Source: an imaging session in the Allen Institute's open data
# Twelve quiet cells and a busy network: two modes of motor cortex in a mouse steering with one neuron

For ten minutes, while a mouse earned 53 drops of water by way of a single neuron in its motor cortex, twelve other cells in the same field did almost nothing. Then they switched on together and stayed on for 19 seconds. The network around them went quiet, the neuron that earned the water fell to baseline, and the task stalled. Nearly six minutes later the same cells did it again. They did it once more after the task was over.

The rest of the time, this patch of cortex worked in short, widespread bursts. The bursts were there before the task began, the controlling neuron was already part of them, and they delivered most of the water. The session shows little new learning. It shows an existing pattern being put to use, and a rare second pattern that takes its place.

## The circuit and the task

Layer 2/3 of primary motor cortex combines input from the thalamus and other cortical areas and passes it to deeper neurons that project towards the brainstem and spinal cord. Here, 352 of its excitatory cells were imaged 150 micrometres below the surface in one head-fixed, six-month-old male mouse. They carried the calcium indicator jGCaMP8s, which brightens when a cell fires. Activity is given as percent brightening over baseline (ΔF/F), or in standard deviations (SD) of a cell's own signal.

One cell, the conditioned neuron, controlled a motorised water spout. On each trial the spout withdrew and a tone sounded. The brighter the neuron, the faster the spout stepped back. If it completed 13 steps within ten seconds, a lick released water, and the next trial waited for the neuron to fall quiet. The task lasted 16 minutes, with about four minutes of rest recorded on either side. Before the first rest, cells in the field had been stimulated with light for 19 minutes, with unknown after-effects.

The control was made harder twice. After 15 easy trials, the same spout speed required 2.25 times as much signal above threshold, and after 33 more trials it required 3.5 times as much. The mouse won 81 of 97 trials. It evidently knew the spout, typically licking 0.11 seconds after its arrival, and may well have practised on earlier days.

The face was filmed, but licks that touched the spout were the only movements available for study. Every statement below about posture or arousal is therefore an inference.

## Twelve cells hold a state for many seconds

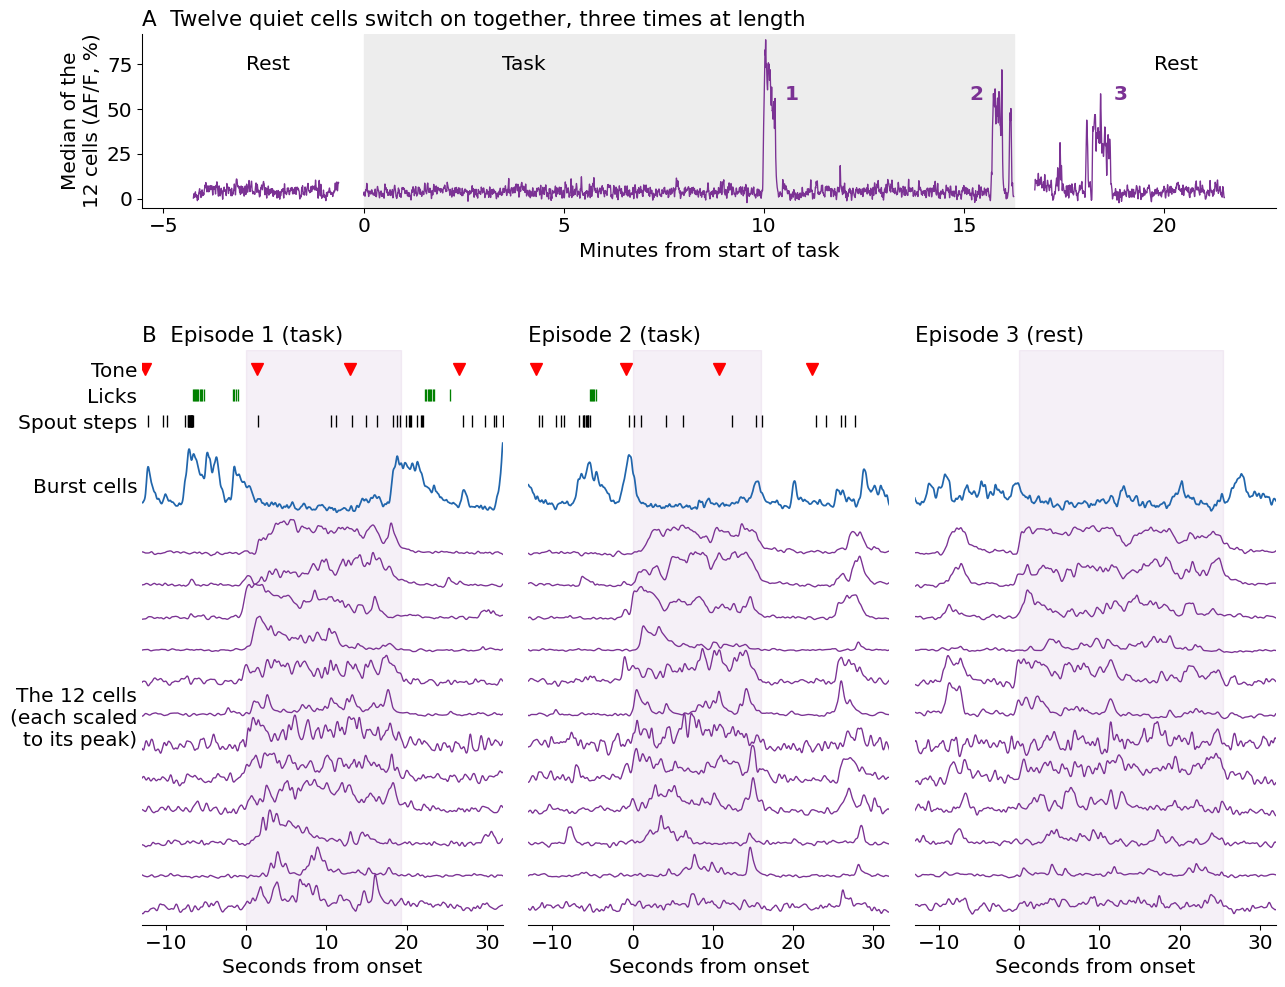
The twelve cells, 3% of the population, were ordinarily among its quieter members, with a median activity of 5% ΔF/F. They had three long episodes, lasting 19, 16 and 25 seconds, in which that median rose to 62%, 57% and 32%. They also came on three times for only one to three seconds. As a group they never switched on in the first rest period or the first ten minutes of the task.

Membership was stable. The cells were singled out by the first episode alone, in which each averaged more than 3 SD above its earlier level. Ten of them were again among the twelve most strongly recruited cells in the second episode, and nine in the third. Across all 352 cells, the pattern of the first episode correlated at 0.93 with the second and 0.89 with the third. None of 56 ordinary 16-second stretches of the task exceeded 0.16. The twelve are the core of a graded group: 18 more cells rose by 1 to 3 SD in the first episode, and about half of those rose again in the second.

The cells shared an on and an off, but little in between. Within the two task episodes, the moment-to-moment correlation between members was typically zero. Some peaked early and faded, while others built up over ten seconds. This order repeated between the two task episodes (correlation 0.77), though not in the episode at rest.

A shift of the brain under the microscope can also produce long plateaus, and one apparent shift occurred during the final rest. It looked quite different. Cells stepped brighter or dimmer at the same instant, in about equal measure, in a pattern unrelated to the episodes (correlation 0.03). In the episodes, each member had its own train of calcium transients, and the surrounding mesh of axons and dendrites, the neuropil, did not brighten. These cells were very probably firing.

## While they are on, the task stalls

During the task episodes the conditioned neuron averaged 0% ΔF/F within trials, against 14% at other times under the same difficulty, though only 3% in other missed trials. The spout advanced at 0.4 steps per second instead of 2.2, and never came within reach. Network bursts, which filled 30% of the task, filled about 5% of the episodes. Three tones sounded inside the long episodes, and none launched a burst or switched the twelve cells off.

Four trials spent half or more of their time inside these episodes. Three were the worst of the session, with 3, 5 and 3 of the required 13 steps. The fourth was won, but only after the episode had ended. Yet the twelve cells do not signal failure as such. They stayed quiet through the other 13 misses and through ordinary lulls between bursts, and their longest episode came when there was no task to fail. Two long episodes during the task are also too few to say whether they caused the stall.

My guess is that they report a held posture. Both task episodes began as a burst died away and ended with another burst, as if the mouse had moved into a position, kept it, and moved out again. Such cells are known. Rat motor cortex contains neurons that fire while a lever is held still and keep firing when the hold is prolonged (Saiki et al., 2014, PLoS One). Occasional cells in mouse somatosensory cortex fire steadily while the forelimb is held displaced, and signals of limb displacement extend into motor cortex (Alonso et al., 2023, Nature Communications).

A steady input from a limb would explain a fixed membership with independent fluctuations. Grooming, a state of disengagement, or activity sustained by local connections remain possible. The late first appearance need not reflect learning, since the mouse may simply not have entered that state earlier.

## The conditioned neuron belongs to a burst that was already there

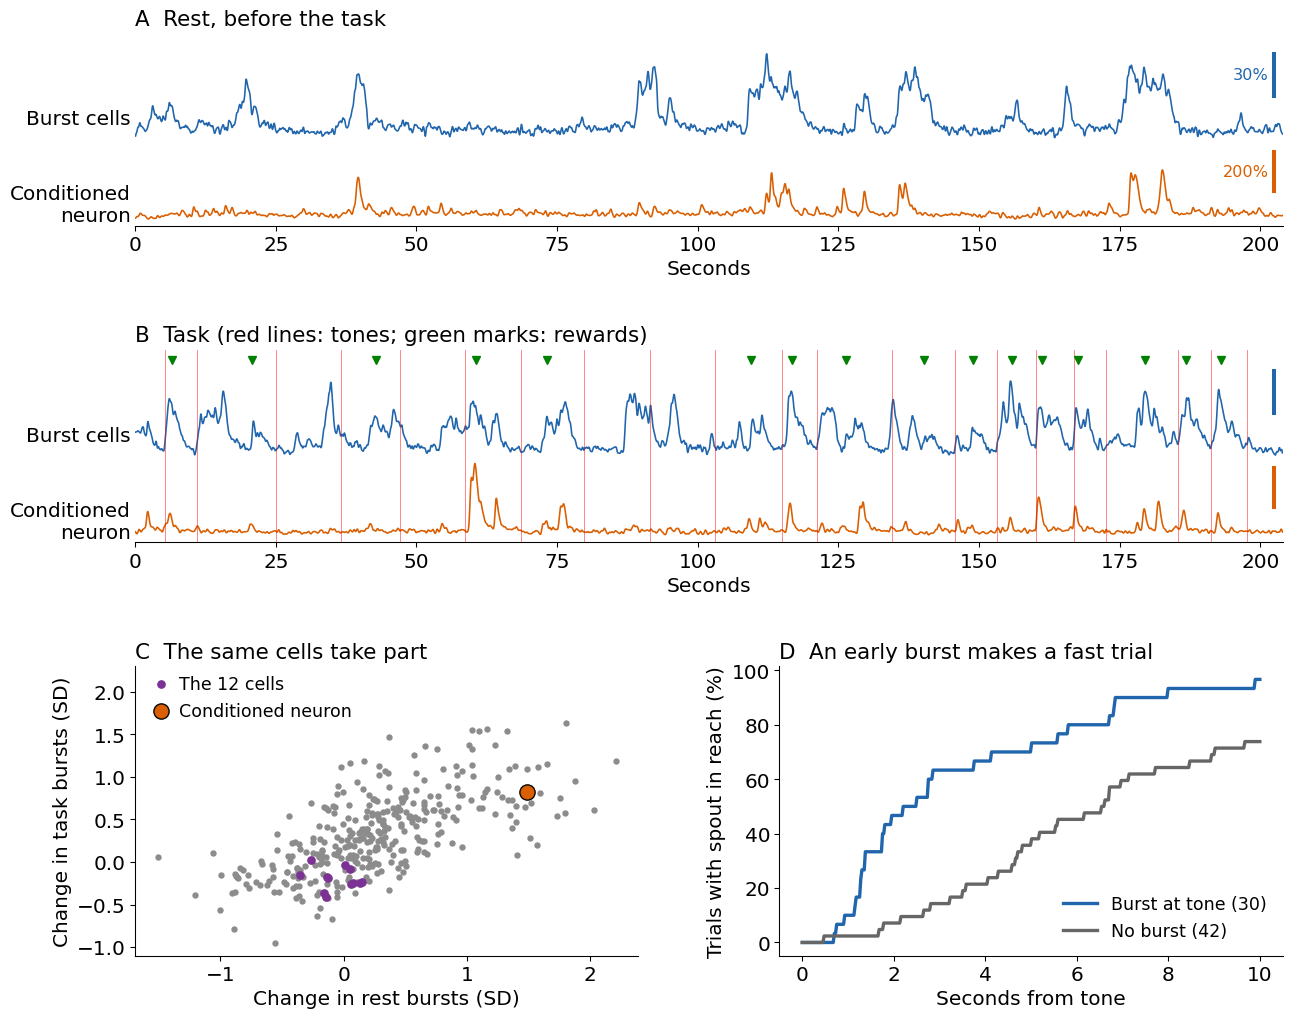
At rest before the task, the network alternated between quiet stretches and a dozen bursts, lasting from under a second to nine seconds. Sixty-one cells besides the conditioned neuron followed these events closely. I call them burst cells, and count a burst when their average exceeds 20% ΔF/F. The twelve sustained cells were not among them.

The conditioned neuron was tightly tied to this pattern before it controlled the spout, ranking 21st of 352 in how closely it followed. It averaged 54% ΔF/F inside resting bursts and 9% outside them.

The task made bursts more frequent. They came 9.5 times a minute, against 3.5 before and 2.5 afterwards, and lasted a median of 1.5 seconds. They drew on largely the same cells: each cell's recruitment at rest predicted its recruitment in the task with a correlation of 0.67. Discounting the neuropil's glow more heavily did not weaken this.

Bursts did most of the work. They occupied 32% of the time in which the spout could move, but produced 65% of its steps and 63 of its 81 arrivals. Of the time the conditioned neuron spent at more than double its baseline brightness, 91% fell inside a burst. The reverse did not hold, as only 19% of bursts drove it that high. A burst was an opportunity for the neuron to fire strongly, and most opportunities passed.

The likely mechanism is a broad shared input that accompanies body movement or arousal and pushes a changing subset of cells past threshold. If so, the mouse could work this single-neuron interface with something it already did at rest. The extra bursts did not make the neuron more active overall: it averaged 12% ΔF/F in the task and 16% in the rest before it.

## The tone starts a burst less than half the time

At the start of a trial, 71 cells (20%) brightened within 0.6 seconds, but so did the neuropil. With each cell's own share of that glow discounted, 35 cells (10%) increased their activity and only two decreased it. The conditioned neuron was among the responders. The spout withdrew just before the tone, so the sound and the spout's movement could both contribute.

The full network response was unreliable. Of 72 tones that found the network quiet, 30 (42%) were met by a burst within 0.8 seconds. Bursts arose from quiet only 13% of the time in the preceding second, and 21% of the time in comparable moments later in a trial.

That early difference shaped the whole trial. With a burst at the tone, the spout arrived in a median of 2.4 seconds and the mouse won 29 of 30 trials. Without one, it took 6.6 seconds, counting misses as ten, and the mouse won 31 of 42. The gap in speed appeared at all three difficulties. Once the conditioned neuron's own early response was allowed for, the burst cells said little more about the outcome, as expected if they matter by carrying that neuron along.

The tone did not become a better trigger with practice. It launched bursts on 5 of 8 easy trials, 10 of 25 medium trials and 15 of 39 hard ones. Population activity just before the tone predicted trial speed only weakly (correlation 0.1 to 0.3 on held-out trials). Whether a burst follows may be settled largely outside this patch, by whether the mouse reacts.

## The neuron was hardly needed at first, and changed little later

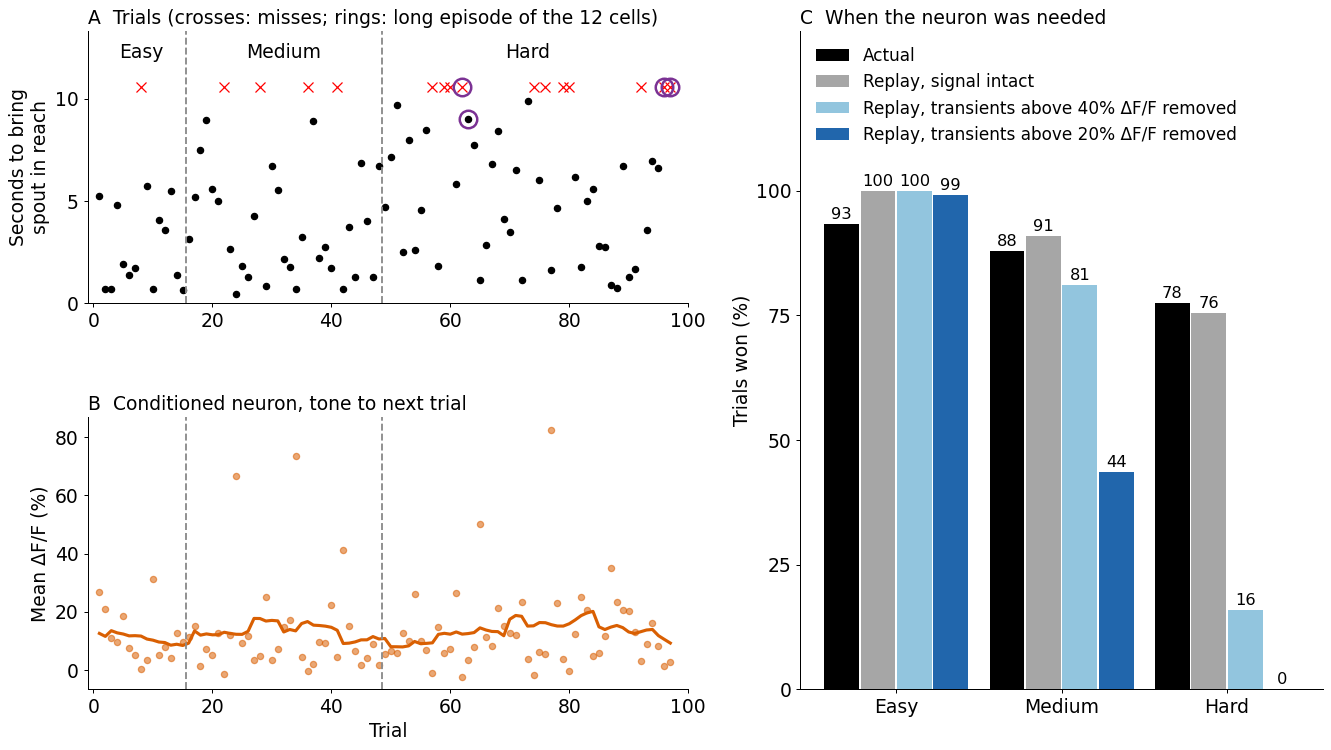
The threshold for moving the spout sat close to the conditioned neuron's typical brightness. Measurement noise crossed it often, and so did the glow of the neuropil, which brightens with network activity. A replay of the recorded signal through a model of the spout estimates what the cell's own calcium transients added. With the signal intact, the replay reproduced the outcome of 94 of the 97 trials it was fitted to.

On the easy setting, the neuron hardly needed to fire. The mouse won 93% of those trials, and the replay still won nearly all of them with every transient above 20% ΔF/F removed. On the medium setting, where the mouse won 88%, small transients began to matter. The replay won 81% without those above 40% ΔF/F, but only 44% without those above 20%. On the hard setting the cell was indispensable, with success falling from 78% to 16% and then to none.

The neuron did not clearly rise to the demand. Its mean activity from one tone to the next trial was 12%, 14% and 15% across the three settings, with no reliable trend. Over the ten trials after each change, it rose the first time and fell the second. Trials simply slowed, and the median time for a win grew from 1.8 to 3.2 to 4.7 seconds. The neuron's few minutes of resting activity from before the task would have won about 69% of hard trials once matched for baseline brightness, close to the 78% achieved. The final rest would have won only about 30%, but by then the focus had apparently shifted and the cell had dimmed.

Some evidence points towards modest learning. The neuron's activity within bursts grew from 22% to 31%, although the trend was reliable for some definitions of a burst and not others, and at least two dozen cells showed a stronger one. Judged throughout by the hard rule, its three stages would have scored 53%, 64% and 76%, a rise that could be chance. Its activity in the last second before arrival climbed from 27% to 48%, but a harder rule selects bigger events even in an unchanged cell.

In a larger study of this kind of task, conditioned neurons roughly doubled their activity within 40 trials and changed more than their neighbours (Daie et al., 2026, bioRxiv preprint). This cell did not clearly do so. One plausible reason is that it had little to learn from. For the first 15 trials water would usually have come without its transients, and after that its habitual firing was nearly enough.

## Around reward, activity passes along a relay

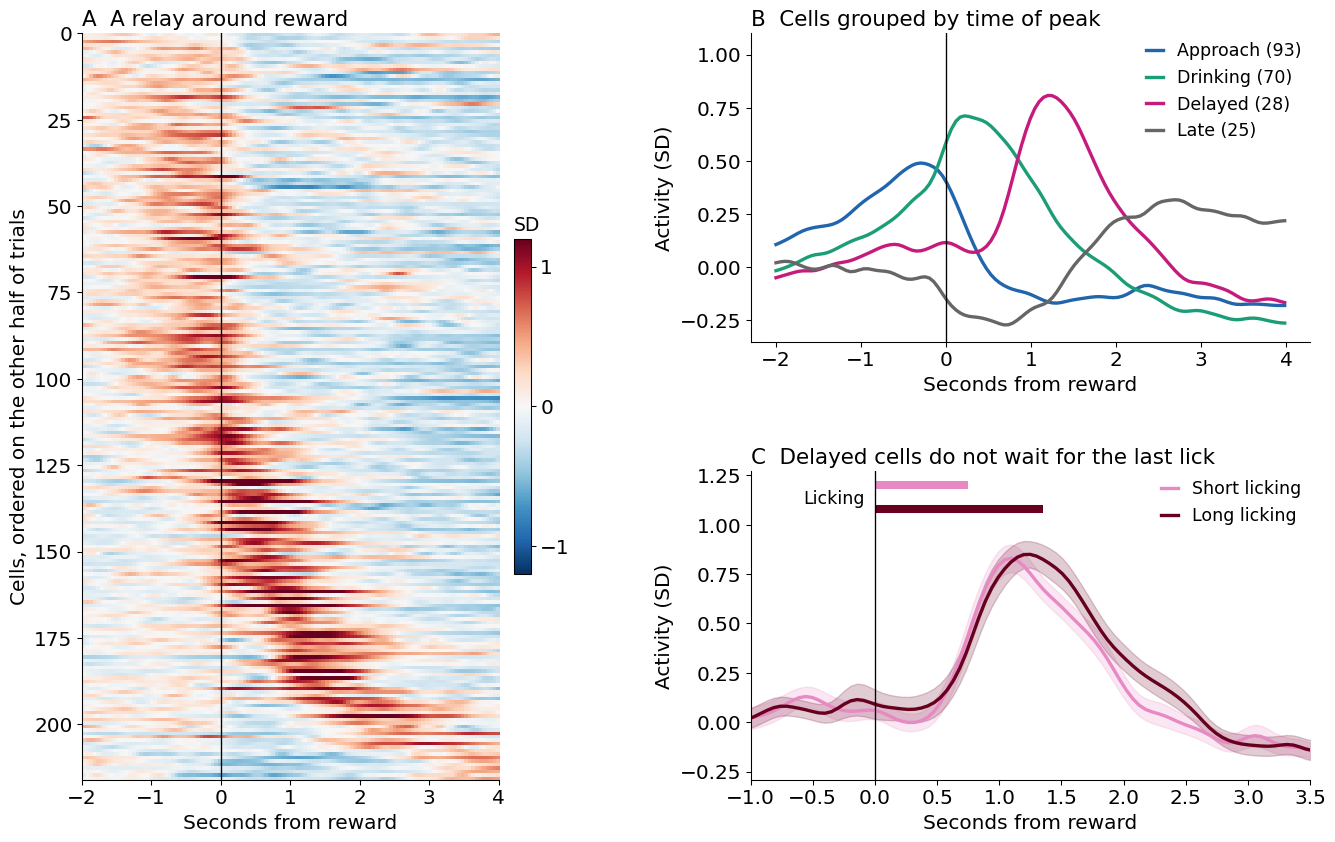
Around the moment of reward, 216 cells (61%) showed a reliable rise in activity, each at its own time. A cell's peak typically differed by only 0.2 seconds between alternate trials.

The peaks form a continuum that can be split into four stages. Ninety-three approach cells peaked as the spout came in, including the conditioned neuron, whose activity brought it there. About a third of them drop out when neuropil glow is discounted cell by cell. Seventy drinking cells peaked in the first 0.9 seconds after water, about the length of a typical bout of licking. Twenty-eight delayed cells peaked between 0.9 and 1.8 seconds. Twenty-five late cells dipped during drinking and rose afterwards.

The approach activity did not just run its course. About a second after reward, burst cells of the approach type retained 31% of their elevation. After equally strong activity with no reward nearby, they retained 70% (p = 0.002). Calcium signals decay slowly, so firing probably stopped even more sharply.

The burst as a whole was not cut short. Only about half of the burst cells were of the approach type, and most of the others were drinking or delayed cells. Taken together, the 61 retained 60% of their elevation after reward and 65% without it. The burst carried on with different members.

The approach cells began to fall about 0.3 seconds before the water came. The simplest explanation is a change of action: whatever the mouse does to bring the spout ends as it prepares to drink. Local inhibition recruited by the drinking cells could sharpen the handover, but inhibitory cells were not observed here.

## The delayed cells do not wait for the last lick

The delayed cells came on about when licking usually stopped, which suggests that they mark the end of the bout. They follow it only loosely. In the third of trials with the shortest bouts, licking ended a median of 0.75 seconds after reward, and in the longest third it ended at 1.35 seconds. The cells reached half their peak at 0.74 and 0.79 seconds. A shift of 0.6 seconds in the last lick moved them by about 0.06 seconds (95% interval, −0.03 to 0.16). The first brief pause in licking may matter more: when it came 0.4 seconds later, they came on 0.15 to 0.2 seconds later.

Licking without water did not reproduce their response. After 17 dry bouts they stayed at their session average, against 0.7 SD above it after water. The drinking cells responded to dry bouts as well, though more weakly than to water (0.3 against 0.6 SD). Dry bouts were shorter, typically three licks against seven, so this comparison is imperfect.

Nor are these pure reward cells, since 25 of the 28 also rose during resting bursts before the task. My guess is that they follow a movement that comes just under a second after water enters the mouth, such as a swallow or an adjustment of the jaw or paws.

## What this adds up to

In this one mouse, the value of the conditioned neuron lay mostly in the company it kept. It fired with a network pattern that existed at rest, that a tone could sometimes launch, and that passed to other cells as the mouse began to drink. A high success rate therefore required little change in the cell itself.

The twelve sustained cells show how much of a circuit's repertoire a short recording can miss. Had imaging stopped nine minutes into the task, they would have passed for weakly active, unremarkable neurons. They proved to be the core of a recurring group that can stay on together for up to 25 seconds. Watching the mouse's limbs at the moment they switch on would be the most direct test of what they represent.

